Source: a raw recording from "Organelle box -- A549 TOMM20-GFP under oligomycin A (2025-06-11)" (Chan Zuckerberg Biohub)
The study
Live, uninfected A549 human lung adenocarcinoma cells, endogenously GFP-tagged at TOMM20 (mitochondrial outer membrane), were given oligomycin A (0.5 or 5 µM), which blocks mitochondrial ATP synthase, or DMSO vehicle, 3 or 21 h before filming. The collection has nine fields in each of six wells, one well per condition; fields of one well may overlap and are not independent replicates.

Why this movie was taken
It is one field of the 5 µM, 21 h condition, not chosen for what it shows. Top left: TOMM20-GFP; top right: brightfield, one plane; bottom left: nuclear stain; bottom right: merge, GFP green, nuclei magenta. Only 3 frames, at 21, 22 and 23 h after treatment, so there is no untreated or early view, and cells can move, divide or detach unseen between frames. Spinning-disk confocal, 0.349 µm per pixel. GFP is a maximum projection that may not span the cells' whole depth. Fluorescence is reduced in size, at fixed contrast with gamma 0.7; the brightest parts can saturate. Bleaching, drift and focus are uncorrected.

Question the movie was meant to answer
What do the mitochondria, nuclei and cell shapes look like 21 to 23 h after 5 µM oligomycin A, and does anything change between frames?

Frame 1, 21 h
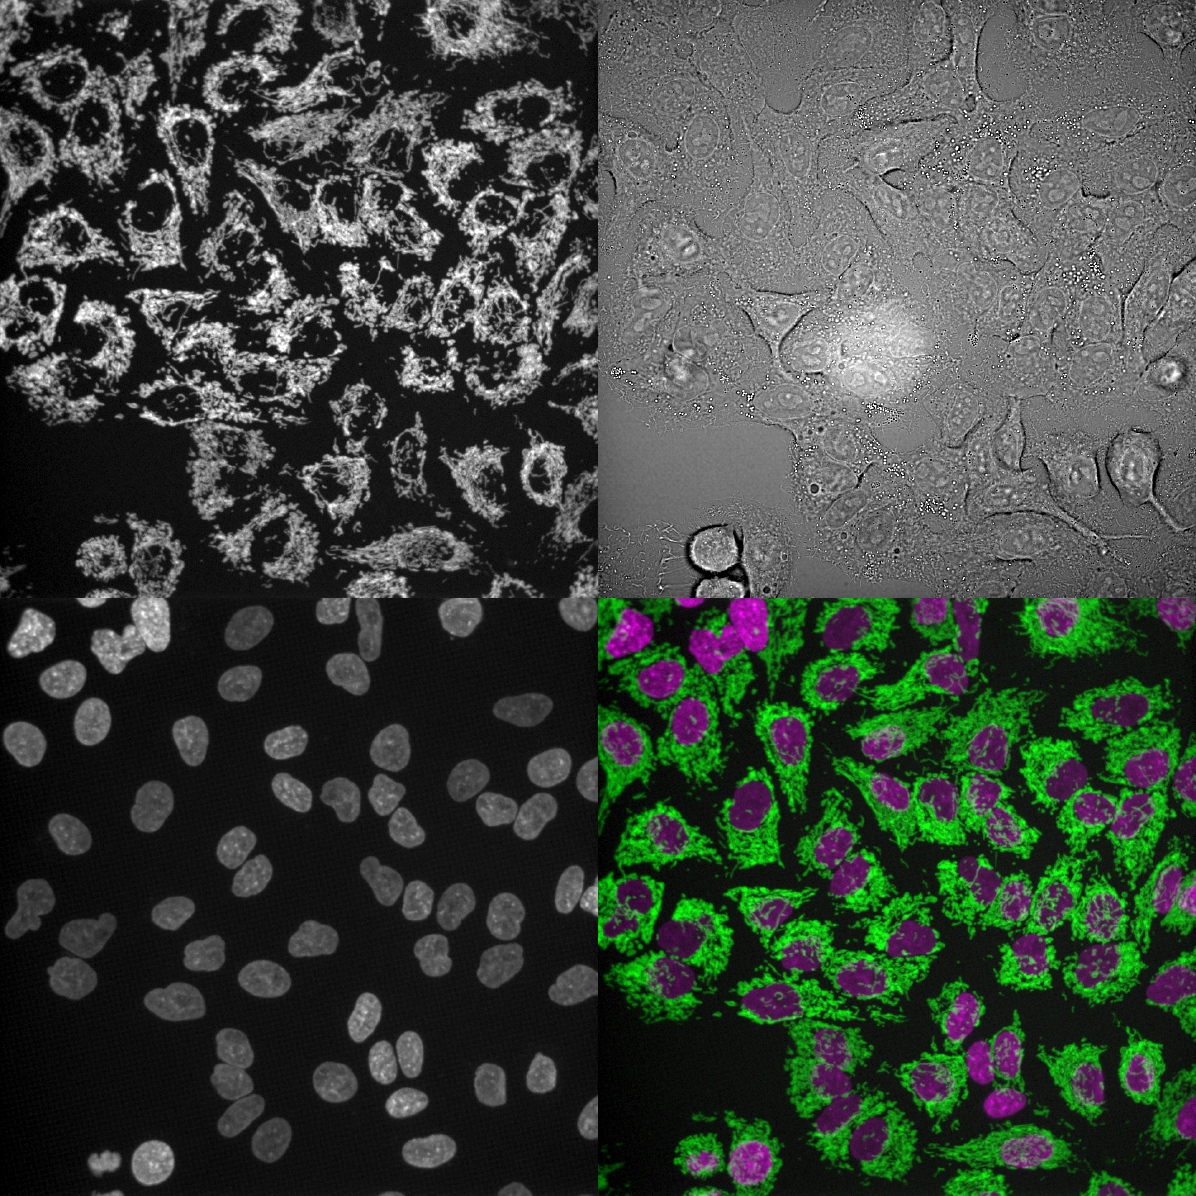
These A549 cells normally make ATP by both glycolysis and oxidative phosphorylation. In mitochondria, respiration pumps protons across the inner membrane and ATP synthase uses their return to make ATP. Oligomycin blocks that proton path, which typically slows respiration and leaves cells dependent on glycolysis. TOMM20-GFP marks the outer membrane, so it reports mitochondrial shape and position, not membrane potential or ATP.

After 21 h of block, most cells remain attached and spread, with oval interphase nuclei and nucleoli visible in brightfield, so there is no widespread death among the cells still here; glycolysis probably sustains them. Their mitochondria crowd around the nucleus as short rods mixed with longer tubules, some passing over or under it, while the thin cell margins hold few. The population is not uniformly fragmented, and two vehicle fields filmed at the same time hold mitochondria at least as short, so there is no sign here that the drug has shifted the balance toward fission.

Some nuclei are indented or lobed. Near the lower-left gap, two rounded cells press against each other, the second cut by the edge of the field. Each holds a compact chromatin bar, the two bars lie parallel, and TOMM20 signal fills the cytoplasm around the fully visible one. They are most likely daughters finishing a division (late anaphase or telophase), still tethered by fine retraction fibres, so cells can probably still divide under the block. A few nuclei lack surrounding GFP, probably because those cells express little tag or their mitochondria lie outside the projection. Refractile granules cluster in the thin cytoplasm; they could be lipid droplets or vesicles.

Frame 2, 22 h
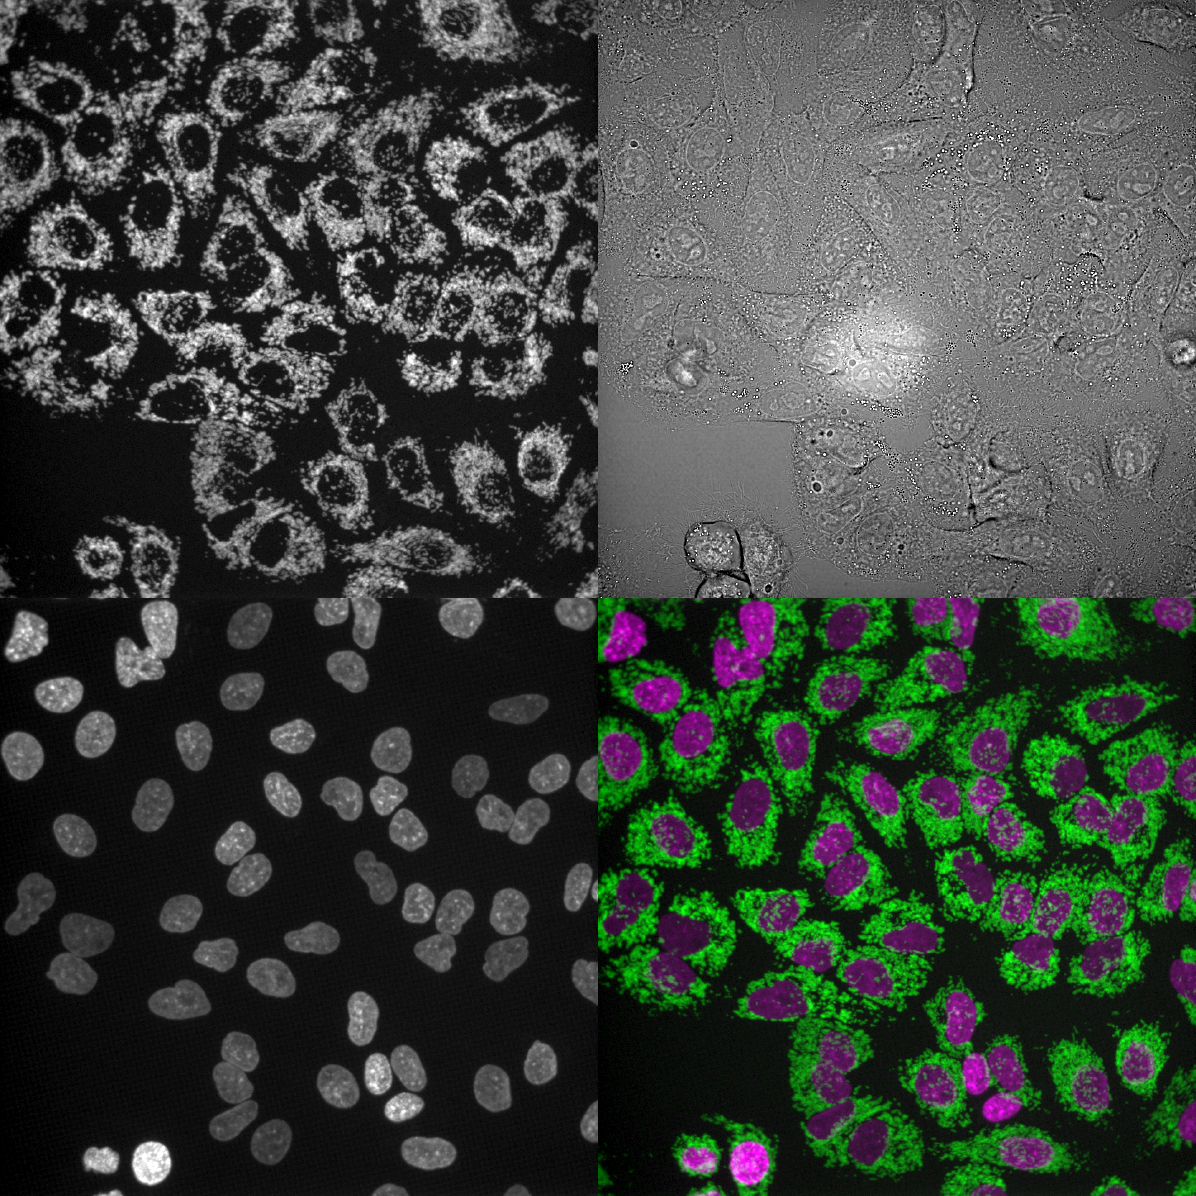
Across this hour the mitochondrial network breaks up in most cells: the longer tubules seen at 21 h are largely replaced by dots and short rods, still gathered around the nuclei. Free mitochondrial ends per unit length rise by roughly a quarter over the field, and the pieces stay sharp and clear of one another, so defocus alone is an unlikely explanation. Fission has probably outpaced fusion. In other cells, energy stress drives this through AMPK acting on MFF, a DRP1 receptor (PMC11451547), and oligomycin can promote cleavage of the fusion protein OPA1, probably by OMA1 (PMC7914502), but neither is measured here. Because oligomycin had already acted for 21 h, such a synchronous shift may reflect added stress from imaging light, temperature or medium on already strained mitochondria.

Several narrow or tailed cells have also become broader and rounder, so cell shape is changing too. Nuclei keep their size and remain intact, with no wave of death, although a few stain more brightly, from dye uptake or chromatin compaction; the strongest rise is in the flat neighbour of the rounded pair.

In the fully visible daughter of that pair, the chromatin bar has spread by about half in area and turned grainy, as expected when chromosomes decondense and a nucleus re-forms after division. The daughter still sits against its sister and has only begun to flatten.

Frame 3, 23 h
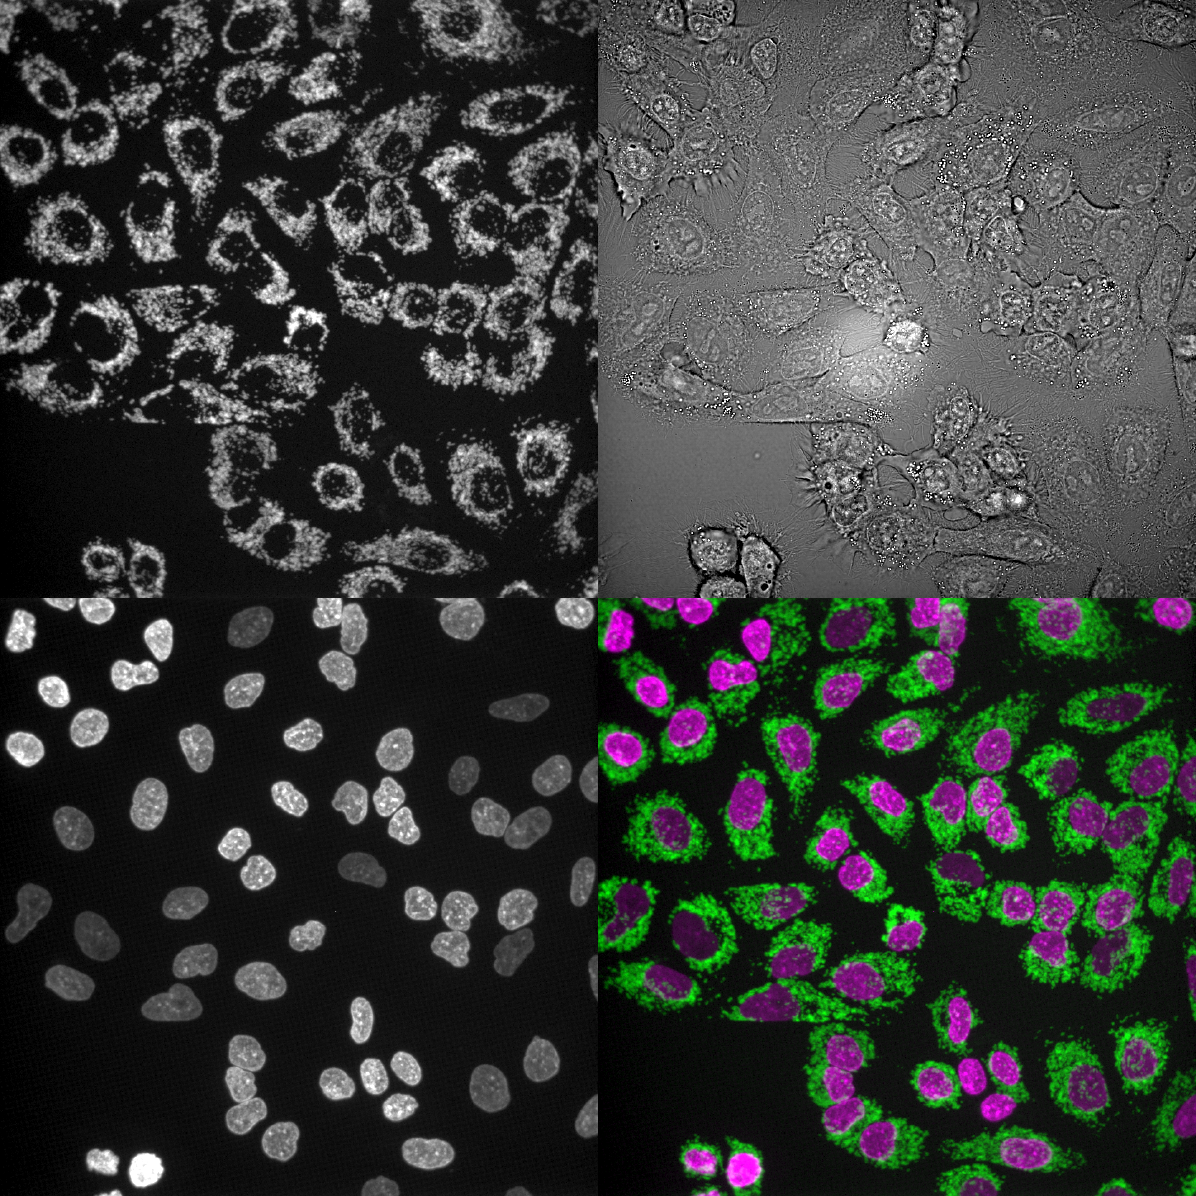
Many cells are now pulling in and rounding, in patches beside neighbours that stay flat. In the upper-left group and the cluster near the gap, margins withdraw and leave spiky retraction fibres still tethered to the substrate; a few contracting cells elsewhere also push out smooth blebs. About two in five of the nuclei that can be followed lose more than 15% of their area, and these nuclei nearly double in brightness. Their summed stain also rises, by about 1.4-fold, so compaction of flattened nuclei probably explains only part of it and extra dye uptake is likely; nuclei that keep their size hardly brighten. Near the centre, one previously spread cell has collapsed into a refractile ball, its mitochondria packed beside a small, lobed nucleus.

Mitochondria remain mostly dots and short rods, so the network has not re-fused, and retracting cytoplasm draws them closer to nuclei. Adhesion has probably weakened relative to actomyosin tension, perhaps from energy stress or early death signalling; imaging stress could add to either. I see no widespread nuclear fragmentation, so death is not established.

The two probable daughters by the gap remain compact and side by side, and the fully visible one keeps a small, grainy nucleus that has not enlarged further, so re-spreading after division seems to have stalled. Their once-flat neighbour has pulled in too, with one of the brightest nuclei in the field.

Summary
A549 cells can make ATP by glycolysis and by mitochondrial ATP synthase. Oligomycin blocks the synthase, so these cells probably depend largely on glycolysis. TOMM20-GFP shows mitochondrial shape and position, not ATP or membrane potential.

At 21 h most cells are attached and spread, with interphase nuclei and perinuclear mitochondria that mix short rods with longer tubules. By 22 h the network has broken into dots and short rods in most cells, probably because fission outpaced fusion, while most cells remain flat. By 23 h the mitochondria have not re-fused. Patches of cells have retracted, leaving fibres on the substrate, and their nuclei are smaller and stain more brightly; one cell near the centre has collapsed into a ball. Neighbours stay spread. Fragmentation thus appears before most retraction, but hourly frames cannot show that it causes it. Widespread nuclear fragmentation, a sign of apoptosis, is not visible. A rounded pair by the lower-left gap is most likely two daughters of a division that was finishing at 21 h.

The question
The movie answers the descriptive question clearly, but the cause only partly. At 21 h cells are mostly spread, nuclei are mostly oval with some lobed, and mitochondria are mixed rods and tubules. Things do change: mitochondria fragment between 21 and 22 h, and between 22 and 23 h many cells retract while their nuclei shrink and brighten. All three frames are needed to see this order.

Other fields filmed the same way help. Two vehicle fields also lose some long mitochondria while being filmed, though less at 22 h, so part of the fragmentation probably comes from filming or handling. Retraction differs more: between the last two frames, 42% of tracked nuclei here and 33% in a second field of this well shrink by over 15%, and 56% in a 0.5 µM field, against 10 and 12% with vehicle. Nuclei also brighten in one vehicle field, so that alone is not a drug effect. In one field given 5 µM only 3 h before filming, nearly all cells round or bleb by the third frame, so collapse does not need 21 h of drug. Oligomycin probably makes cells more vulnerable to a stress met during filming, but each condition is one well, and the vehicle fields are sparser. Replicate wells, and wells imaged only once at the end, are the essential comparison.

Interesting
1. Fragmentation is widespread, whereas retraction is patchy; many flat cells at 23 h have dotted mitochondria. Fragmentation is therefore probably insufficient for rapid retraction (moderately sure). Filming every few minutes with ATP and actin reporters, with or without DRP1 inhibition, would test the link.

2. In a small cluster in the lower part of the field, cells with little visible TOMM20-GFP also round by 23 h, and their nuclei already brighten at 22 h. GFP in the cell itself is thus probably not required, although nuclear-dye phototoxicity, dye uptake or signals from neighbours remain possible (low to moderate confidence). Nuclei that shrink by 23 h tend to stain more brightly at 22 h, which fits either dye damage or early loss of dye exclusion, but the difference is weak. Varying light dose, omitting the dye and adding a death marker would separate these.

3. The rounded cells by the gap hold parallel chromatin bars at 21 h. In the fully visible one, chromatin spreads and turns grainy by 22 h but gains nothing more by 23 h, and the cells stay compact. Division therefore probably reached nuclear re-formation under the block, while re-spreading stalled (moderate confidence, since the sister is mostly outside the field). A clearer pair in another field of this well separates its chromatin and partly flattens by 22 h, then rounds again. Lamin and tubulin reporters with a view of both daughters would confirm it.

